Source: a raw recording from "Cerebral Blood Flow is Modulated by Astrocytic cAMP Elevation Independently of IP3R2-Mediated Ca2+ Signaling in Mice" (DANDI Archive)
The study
The authors ask whether raising cAMP in mouse cortical astrocytes, which wrap brain blood vessels, changes vessel diameter, and whether this needs calcium release through the IP3 receptor type 2 (IP3R2). Astrocytes express bPAC, a bacterial adenylyl cyclase that makes cAMP under blue light, delivered by AAV.

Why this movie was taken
It is one of a series of recordings from bPAC and control mice given a 1 s blue-light pulse; it was not chosen for what it shows and may be uneventful. Female, 12 weeks, ketamine-xylazine anaesthesia; the file's strain field names an Itpr2 (IP3R2 gene) mutant line, but the caption does not state the genotype at that gene. Somatosensory cortex from above, one-photon macroscope. Albumin-mScarlet labels plasma; astrocytes, cAMP and calcium are not shown. Left: fluorescence. Right: smoothed change from the first 18 s (grey none, white brighter, black dimmer, ±5%). Bright lines on both walls mean widening, dark lines narrowing, one of each movement. Clip 0 to 119.2 s, 150 frames, about 0.8 s apart, each averaging 4 raw frames; light on 18.9 to 19.9 s, when leak into the camera can dim all vessels. Sideways shifts and broad brightness changes were corrected. Scale not recorded.

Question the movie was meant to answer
Do the surface vessels change in diameter after the blue-light pulse, and if so which, when and in what direction?

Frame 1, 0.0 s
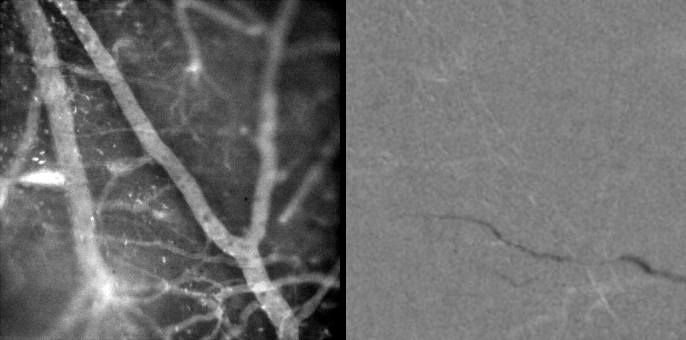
The system is the vascular network on the surface of somatosensory cortex, seen through its albumin-mScarlet plasma. Broad, smooth trunks that join at a Y and gather finer branches are probably veins. A thin vessel that crosses the trunk just below the Y, with its own fine branches, could be an arteriole or a small venule, because flow direction and wall type are not shown. In arterioles, smooth muscle sets lumen diameter: calcium-driven contraction narrows it, and relaxation widens it. Veins have little contractile muscle and mostly follow pressure and volume passively. Astrocyte processes lie against these vessels, so the experiment asks whether bPAC-made cAMP in astrocytes reaches the smooth muscle, and whether IP3R2 calcium release is needed. This mouse carries bPAC in its astrocytes, but its genotype at Itpr2 is not given.

No blue light has been given yet. The thin vessel is already off its own baseline mean: a dark line follows its course on both sides of the trunk. It may be narrower than its average over the first 18 s, or it may be carrying more red cells, which exclude albumin and absorb light. A single line cannot tell these apart. The broad trunks show only faint wall lines and are at most about 2% wider than their baseline. Any later response must exceed this pre-light variability.

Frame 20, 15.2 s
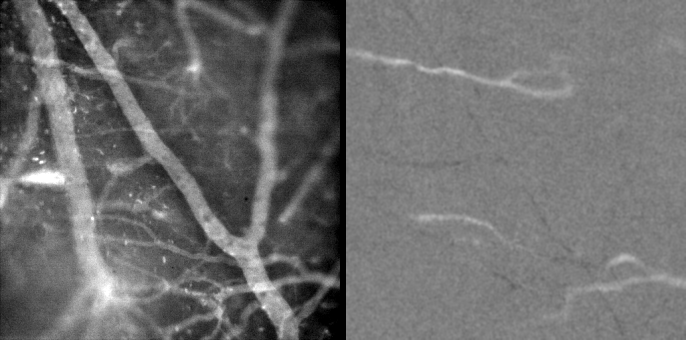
Before any blue light, the thin vessels fluctuate strongly and out of step, while the trunks stay within about 2% of their baseline width. The winding vessel, the lower of two limbs crossing below the Y, brightens near 4.8 s, and the outer stretch it shares with its neighbour is bright by 6.4 s. It is dark by 9.6 s and bright again by 15.2 s. That is about one 10 s cycle, close to the 0.1 Hz arteriolar vasomotion known from other mouse cortex (PMC12096159). The looped vessel beside it goes from dark to bright. An upper crossing vessel, barely changed at 12.8 s, brightens at its fork by 14.4 s and along its whole length by 15.2 s.

Spontaneous arteriolar relaxation could do this, but the signal is a single line along each vessel, and the bright vessels do not look broader. At 8.0 s the short loop is dark in one part and bright in the next, which fits pockets of red-cell-poor, albumin-rich plasma passing through. A light response will need paired wall lines, or a larger, better-timed change.

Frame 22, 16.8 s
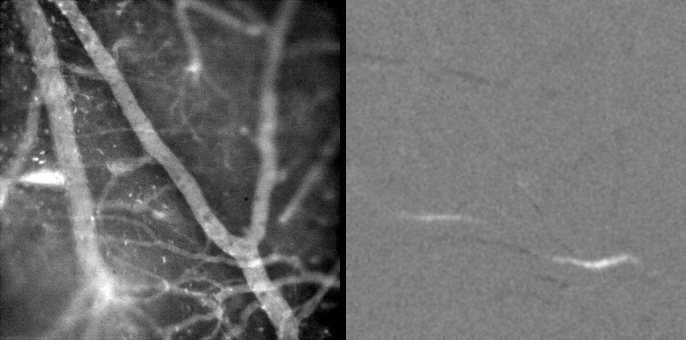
Before the light, albumin-rich plasma is probably travelling through the thin vessels in pockets, between stretches richer in red cells. Below the Y, the looped vessel's bright stretch starts as a short arc, then spreads across the trunk toward the left-hand trunk by 16.8 s. The vessel farther along that side loses its bright signal from the end nearest the Y, and darker stretches appear between the two. Moving, alternating segments suit an uneven mix of plasma and red cells better than a wall movement, although sampling every 0.8 s makes flow direction tentative.

The upper crossing vessel clears within about 0.8 s, and in order: its fork end, which brightened first, is clear at 16.0 s while the end beyond the left-hand trunk is still bright, and by 16.8 s the vessel is slightly dark. A plasma-rich stretch running from the fork toward the left-hand trunk would do this; smooth muscle contraction would not be so fast. The winding vessel also fades within 1.6 s, so its 10 s cycle is probably not vasomotion. The trunks show no clear paired wall lines and therefore no resolved diameter change.

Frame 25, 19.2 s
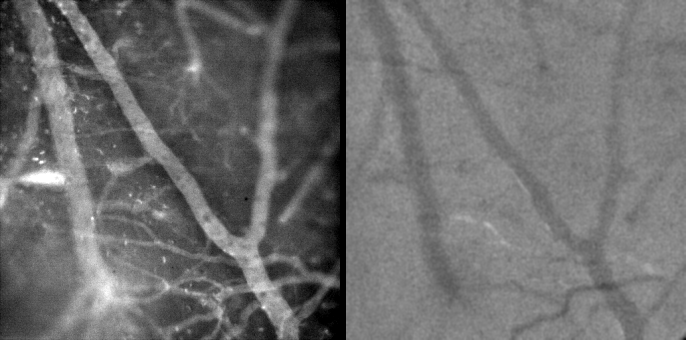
In this bPAC mouse the blue light should now be starting cAMP production in astrocytes, but no vessel shows a resolved diameter response yet. All the trunks dim at once across their full width at 19.2 s. Light leak would do exactly this, whereas narrowing should darken mainly the two walls.

The winding vessel crossing the lower trunk deserves watching. It goes from partly bright before the light to darker than the trunks, so leak may not explain all of it. A red-cell-rich stretch could add to the dimming, as could narrowing, but one frame during the pulse cannot separate them.

Before the light, the plasma-rich stretches keep rearranging: the crossing stretch leaves the trunk by 17.6 s, and a bright arc toward the left-hand trunk persists and then breaks up. A short streak on one side of the trunk above the Y precedes the light and has no partner on the opposite wall, so it is probably uneven plasma flow rather than dilation.

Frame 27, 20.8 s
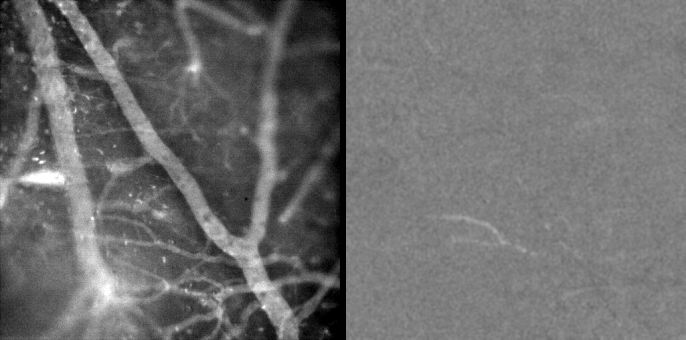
The light pulse has ended, and within about a second the vessel bed is back near its own baseline, with no resolved diameter response. The trunks lose their full-width dimming by 20.0 s and show no paired wall lines, so light leak accounts for it and the veins have not measurably narrowed.

The winding vessel across the lower trunk stays dark at 20.0 s, when the trunks have already recovered, so leak alone did not cause its dimming. It then clears by 20.8 s, with its outer part faintly bright. That reversal is fast for smooth muscle relaxing, so a passing red-cell-rich stretch is more likely than a brief narrowing.

Between the left-hand trunk and the Y, plasma-rich blood now marks two fine branches that meet in one vessel. This pattern began before the light, so it is not evidence of a response. Any astrocyte cAMP made by bPAC may need longer to affect vessel tone.

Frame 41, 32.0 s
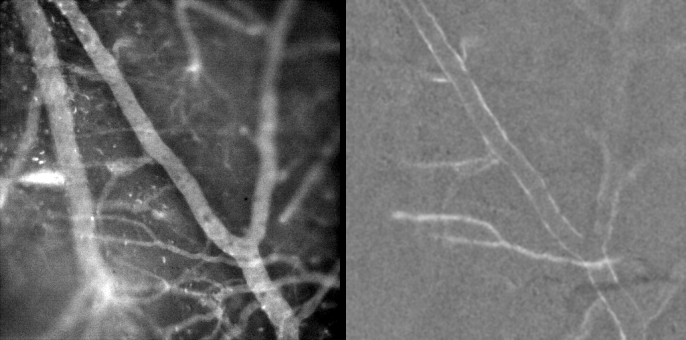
The trunk running from the upper left through the Y is now widening, the first resolved diameter change in this movie. Thin bright lines appear on parts of its walls by 24.8 s, about 5 s after the light, when it is nearly 2% wider. They stay weak through 31.2 s, then strengthen on both sides at 32.0 s, when it is 5 to 6% wider. Before the light its width stayed within about 2%. The lines continue below the Y, with fainter ones on the other arm and a side branch. Both walls move outward and stay equally sharp, so neither defocus nor a sideways movement explains the step. The left-hand trunk changes little.

If this trunk is a vein, it probably distends passively as inflow rises; if it is an arteriole, its muscle is relaxing. A delay of seconds would suit astrocyte cAMP, but one recording cannot exclude a spontaneous change.

The trunk crossing below the Y turns bright at 21.6 s, and the shared vessel with its upper fine branch is continuously bright from 23.2 s. It brightens without becoming broader, so plasma-rich blood is more likely than dilation. The winding vessel brightens only briefly near 28.0 s, still consistent with passing plasma.

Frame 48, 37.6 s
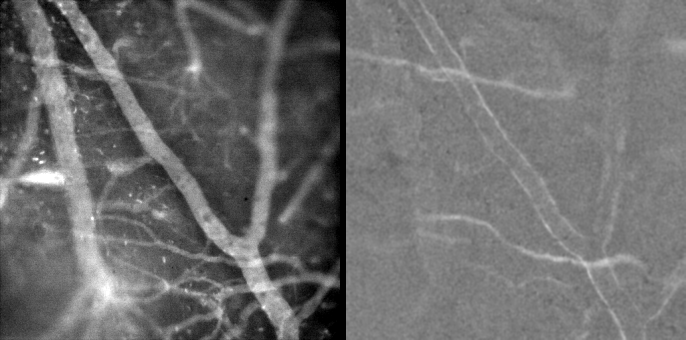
The trunk through the Y stays wider through 37.6 s, about 18 s after the light, so the strengthening at 32.0 s was not a momentary movement. It peaks near 32.8 s at about 7% above its baseline width and is still 4 to 5% wider at 37.6 s. Both walls keep bright lines in every frame, with no dark partner as a sideways shift would give, and the walls stay sharp. The widening is uneven along the tree: the other arm gains nearly 3%, the stem below the Y about 2%, and the left-hand trunk less than 1%. That points to a change in the territory this trunk serves rather than in the whole field. Slow filling of a vein is plausible, and the timing suits a cAMP-driven cause without proving it.

The fine branches below the Y break into separate bright stretches at 35.2 s and partly rejoin by 37.6 s, as moving plasma would. The upper crossing vessel brightens faintly from 35.2 s and strongly at 37.6 s, as a single line. It did much the same before the light, so this is not evidence of a response.

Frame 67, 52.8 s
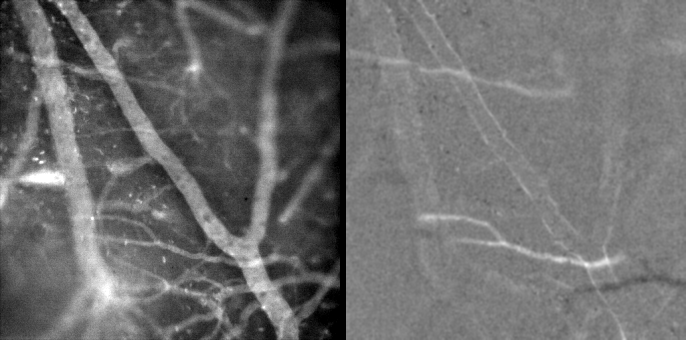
The trunk through the Y does not hold its widening: it falls to about 1% above baseline by 40.0 s and stays there through 48.0 s. It then widens again, from 48.8 s, reaching about 6% at 51.2 s with lines on both sides, and is down to about 3% by 52.8 s. The response is therefore transient and recurrent rather than sustained. At 50.4 s the other arm and a side branch also gain bright edges, so a shared cause is likely. Rising inflow distending a vein would do this; defocus would not, because the walls stay as sharp as before the light. The first widening followed the light by seconds, while this second one comes half a minute later, so it could be a slow oscillation in tone or inflow.

The shared vessel crossing below the Y is bright in every frame here, even while the trunk is near baseline, and so is most of the upper fine branch. Its profile brightens without broadening, so prolonged plasma enrichment fits better than dilation. The lower fine branch still fades and returns. The upper crossing vessel fades by 40.0 s and returns before the trunk does, and the winding vessel darkens repeatedly, again at 52.8 s. Both resemble their pre-light fluctuations.

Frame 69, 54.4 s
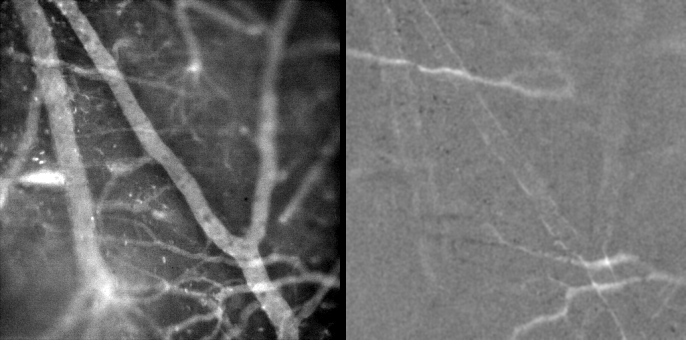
Albumin-rich plasma now seems to be moving through the fine vessels below the Y, while the trunk narrows back to 2 to 3% above baseline. The two fine branches and the vessel they share lose their brightness from the end nearest the left-hand trunk: the lower branch is already slightly dark at 53.6 s, and by 54.4 s strong signal remains only where the shared vessel crosses the trunk and just beyond. A trailing edge moving this way favours passing plasma over relaxing walls. If that is the flow direction, the branches converge, as in a draining venule, though three frames make this tentative.

The winding vessel switches from dark to bright within 1.6 s, first at the trunk and its far end, and last in the outer stretch it shares with its neighbour. Muscle relaxation is unlikely to reverse it that fast; a plasma-rich stretch replacing a red-cell-rich one fits better. The upper crossing vessel's brightness also reaches its fork.

The trunk's wall lines are faint and patchy, so its second widening is ending and there is no sustained diameter response.

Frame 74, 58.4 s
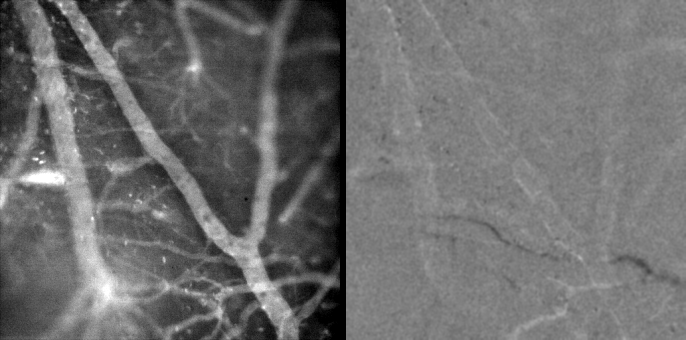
Red-cell-rich blood is probably replacing plasma-rich blood in the fine network below the Y, while the Y trunk settles 1 to 3% above its baseline width about 39 s after the light. The upper fine branch turns dark by 55.2 s. Its shared vessel fades where it crosses the trunk, brightens again at 56.8 s, then darkens beyond the trunk at 57.6 s. By 58.4 s that darkness has spread outward into the stretch it shares with the winding vessel.

This bright-to-dark reversal within 0.8 s, followed by outward spread, favours moving blood over a wall change. It also suggests two streams converging, so this network is more likely a small venule than an arteriole.

The upper crossing vessel loses its brightness too, first at its fork end and then entirely by 58.4 s, so its enrichment was temporary. Faint, patchy lines persist on both arms of the Y, and the left-hand trunk has slowly become 1 to 2% wider. These changes are small beside the Y trunk's two earlier widenings, and could reflect shared pressure.

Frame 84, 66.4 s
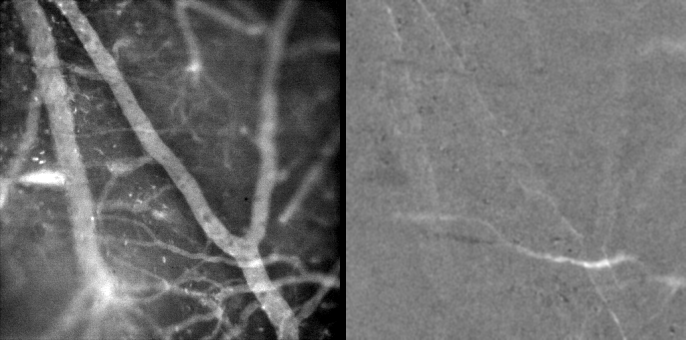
Plasma-rich and red-cell-rich stretches keep trading places in the fine network below the Y, with no new trunk widening about 46 s after the light. The shared vessel, dark at 60.0 s, recovers by 60.8 s. It has a short bright segment over the trunk at 62.4 s, nearly loses it at 64.0 s, then brightens outward at 64.8 s. By 66.4 s brightness also occupies the upper fine branch as far as the left-hand trunk, while the lower branch stays slightly dark and the winding vessel has faded. Such independent changes favour uneven blood composition over shared relaxation.

The winding vessel and the outer common stretch change together while the upper limb goes its own way. Two streams that join in the common stretch would behave like this; limbs fed from it should share its changes. The brightness reaching farther along the upper branch at 66.4 s may mean that a more distant tributary is now plasma-rich.

The upper crossing vessel brightens along its length at 60.0 s and nearly clears within 0.8 s, too fast for muscle. The Y trunk stays only 1 to 3% wider than baseline, with patchy wall lines.

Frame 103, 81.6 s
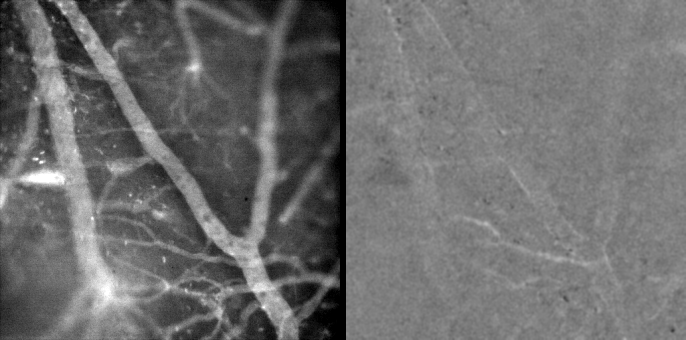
About a minute after the light, the fine network below the Y still fluctuates, and the Y trunk has only a small further widening. The winding vessel and the outer common stretch brighten from 68.8 s, peak near 71.2 s, stay bright through 76.8 s and are near baseline by 81.6 s. Both limbs and their common stretch are bright together at 71.2 s, as when two plasma-rich streams meet. The neighbouring limb is near baseline at 73.6 s while the common stretch stays bright with the winding vessel, so the common stretch is following the limb that still carries plasma. Uniform relaxation of the tree is unlikely.

Meanwhile the upper fine branch brightens near the left-hand trunk by 76.8 s, and by 81.6 s its signal reaches the trunk below the Y. That also suits flow from the branches toward the common stretch, as in a draining venule.

The trunk through the Y shows bright lines on both walls at 76.8 s, about 3% wider than baseline, with edges on the other arm; they weaken by 79.2 s. This is about half the size of its earlier widenings. The upper crossing vessel's brightening at 71.2 s is also gone by 73.6 s.

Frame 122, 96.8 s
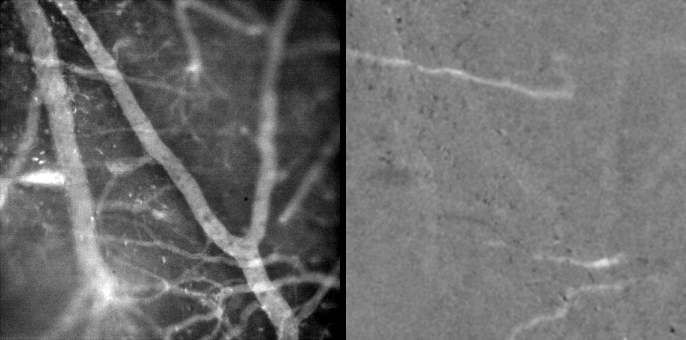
The fine network below the Y still exchanges plasma-rich and red-cell-rich blood more than a minute after the light, while the Y trunk stays within 1 to 2% of its baseline width. At 84.0 s the winding vessel and the common stretch are dark while the neighbouring shared vessel is bright. By 89.6 s that common stretch is bright with the shared vessel and the winding vessel is near baseline, and by 96.8 s the winding vessel has itself brightened. Opposite changes in the two limbs, with a common stretch that follows each in turn, again fit converging streams.

The shared vessel's trunk crossing stays bright from 84.0 to 96.8 s while its ends change. It is no broader than when dark, so slow plasma clearance fits better than local dilation. The upper crossing vessel brightens along its whole length at 92.0 s, clears by 94.4 s and returns by 96.8 s, which suits passing plasma more than muscle relaxation. The Y trunk's wall lines remain faint and patchy, and almost vanish at 86.4 and 96.8 s.

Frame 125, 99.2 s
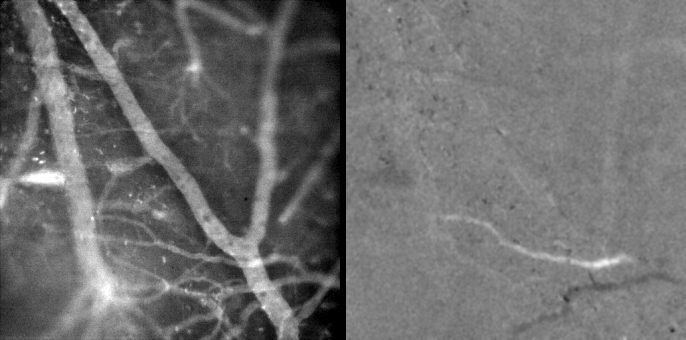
About 79 s after the light, red-cell-rich blood is probably replacing plasma-rich blood in the winding vessel, with no resolved diameter response in the trunks. Its brightness first fades at the end farthest from the common stretch at 97.6 s. By 98.4 s that limb is dark up to the trunk crossing, while the common stretch is still bright in continuity with the shared vessel. By 99.2 s the common stretch is dark too. This ordered spread favours flow from the winding vessel outward, and is too fast for muscle contraction.

The upper fine branch fills by 97.6 s and its bright signal then reaches farther toward the left-hand trunk, while the shared vessel loses its outermost part by 99.2 s. The common stretch darkens although the shared vessel is still bright up to its last part, so that limb is not being supplied from the common stretch. Its own flow direction is less clear: the lengthening signal could mean a more distant tributary turning plasma-rich.

The upper crossing vessel clears by 98.4 s, its fork end first, again suggesting plasma passing from the fork toward the left-hand trunk.

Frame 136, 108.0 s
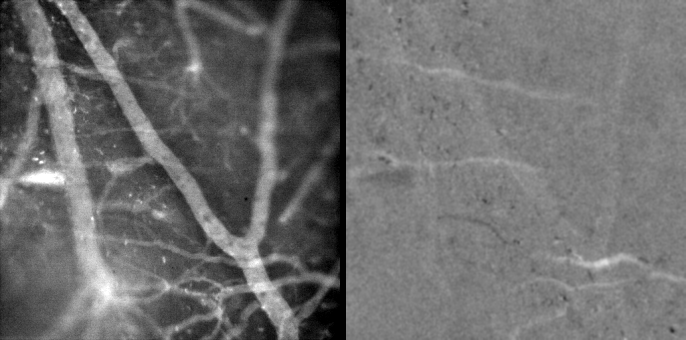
Plasma-rich stretches are now running through more of the fine vessels, about 88 s after the light, while the Y trunk stays within about 2% of its baseline width. At 104.0 s the upper fine branch is bright only near its junction. By 104.8 s its signal has reached the left-hand trunk, and by 106.4 s it continues past it as the common stretch clears. By 108.0 s the branch is slightly dark, while the shared vessel and common stretch are bright again. The branch apparently crosses the left-hand trunk, so it does not end there. Its signal lengthens away from the Y, but the limb is brightest just as the common stretch clears, so it is probably not fed from there. Its flow direction stays unresolved.

A previously quiet thin vessel crossing the left-hand trunk brightens at 106.4 s, then its signal extends to the Y trunk and weakens behind, as a passing plasma pocket would. The upper crossing vessel is dark at that moment but bright before and after, which argues against a shared imaging effect and is too fast for muscle. The Y trunk's wall lines stay faint.

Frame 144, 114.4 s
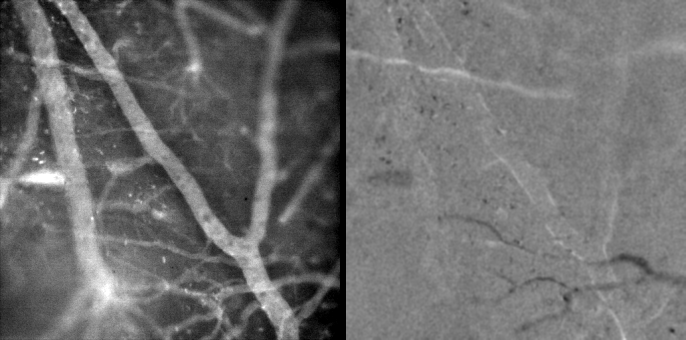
The Y trunk widens again, briefly, about 90 s after the light. It is 1 to 2% above baseline at 108.8 s, about 5% at 111.2 s with clear lines on both walls, and about 3% by 114.4 s. The other arm shares the change, mainly along one wall, while the left-hand trunk shows only faint edges. The walls stay sharp, so this is a real widening and not defocus. Coming a minute and a half after the pulse and resembling the episode near 51 s, it is more likely a recurring passive distension of a vein than a new effect of the light.

Below the Y, both limbs are bright together at 108.8 s, and by 110.4 s signal lingers only in the outer common stretch. A new plasma-rich stretch enters the winding vessel's feeder at 111.2 s and reaches the trunk crossing and common stretch by 112.0 s, again supporting outward flow there. Red-cell-rich blood then probably fills the network: the shared vessel is strongly dark by 113.6 s. Narrowing could contribute, but the upper crossing vessel brightens meanwhile, arguing against one shared cause.

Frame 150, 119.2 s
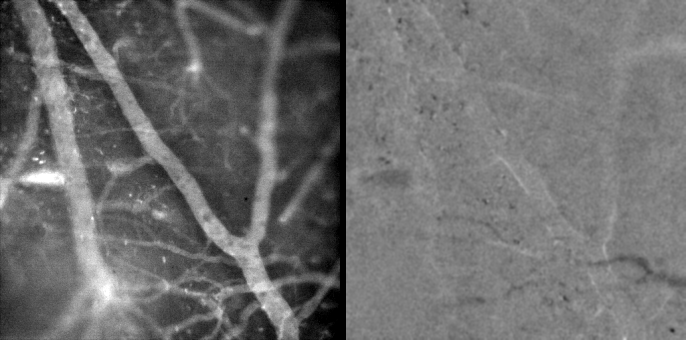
Red-cell-rich blood is probably passing through the fine network below the Y in separate stretches, and the movie ends about 99 s after the light with the Y trunk only 2 to 3% wider than before it. The winding vessel's trunk crossing clears by 116.0 s, turns strongly dark into the common stretch at 117.6 to 118.4 s, then nearly clears at 119.2 s, too fast for muscle. The shared vessel beyond the trunk stays dark throughout, so modest narrowing remains possible there.

The upper fine branch's dark stretch lengthens toward the Y trunk at 117.6 s, crosses it by 118.4 s and at 119.2 s remains mainly beyond it. That supports flow outward to the common stretch, so both limbs would converge as in a venule.

The upper crossing vessel clears by 117.6 s. The Y trunk's edges remain weak and uneven, with no narrowing below baseline. The trunk's widening after the light was therefore transient. This mouse has bPAC, but without a cAMP readout or its Itpr2 genotype the recording cannot show that astrocyte cAMP caused it, or whether IP3R2 was needed.

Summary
Surface vessels carry albumin-rich plasma and red cells. Their lumen is set actively by smooth muscle in arterioles and mostly passively by pressure in veins. Astrocyte cAMP made by bPAC would have to act through this system. Before the light, fine vessels already switched between bright and dark (0 to 17.6 s), while the broad trunks stayed within about 2% of baseline width. At 19.2 s the trunks dimmed across their width, as light leak would cause, and they recovered by 20.0 s. From 24.8 s the trunk through the Y widened, weakly at first, then to about 7% at 32.8 s. It was back to about 1% by 40.0 s, widened again to about 6% at 51.2 s, by about 3% near 76.8 s and by about 5% at 111.2 s. Both walls moved apart and stayed sharp, so these are real widenings, not defocus. Throughout, fine vessels brightened and darkened, often within 0.8 s, without becoming broader. Passing plasma-rich and red-cell-rich stretches explain this best. The crossing below the Y was bright in every frame from 23.2 to 54.4 s, but only occasionally before the light.

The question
Yes, one vessel tree changes: the Y trunk widens, beginning about 5 s after the pulse, peaking near 7% at 32.8 s and ending by 40.0 s. The change is transient, and it recurs at 51.2 and 111.2 s. The other arm gains about 3% in step, the left-hand trunk only drifts up by 1 to 2%, and no trunk narrows clearly. A link to the light is supported by other recordings in the dataset. A second one from this mouse shows a trunk widening by about 6% with a similar delay, and so does one from another bPAC mouse, by about 10%. In a third bPAC mouse a comparable trunk did not respond. In two control mice comparable trunks stayed within about 2% over the same period, although one stretch drifted steadily. The 18.9 s before the light are too short to rule out a spontaneous start, and the later episodes may well be spontaneous. Fine vessels give single lines without broadening, so they show no resolved diameter change. Without a cAMP readout or the Itpr2 genotype, this recording cannot prove that cAMP was the cause or test the need for IP3R2. Blue light alone can dilate arterioles under ketamine-xylazine, but left veins unchanged (PMC5290324).

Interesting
1. The Y trunk widens after the light and then again, about 18 and 78 s after its first peak, with the other arm in step. If it is a vein, it probably distends as inflow from dilated arterioles rises, with later swings in tone or pressure. I am fairly confident of the widening, and have low confidence in the cause. Repeated pulses with long light-free periods, recorded blood pressure and a smooth-muscle label would test this.

2. Fine vessels alternate between plasma-rich and red-cell-rich blood before and after the light (0.0, 54.4 and 119.2 s). Some nearly double their contrast at unchanged width, which could mean uneven red-cell delivery, perhaps deepened by anaesthesia. I am moderately to fairly confident. Labelled red cells, imaged fast alongside the plasma by two-photon microscopy, would separate composition from diameter.

3. In the network below the Y, changes in the winding vessel reach the common stretch about 0.8 s later, and the common stretch follows that limb far more than its neighbour (97.6 to 99.2 s and 111.2 to 112.0 s). This suits streams converging in a small venule, though the neighbour's own direction stays unclear. My confidence is moderate. Line-scan velocity would settle it.

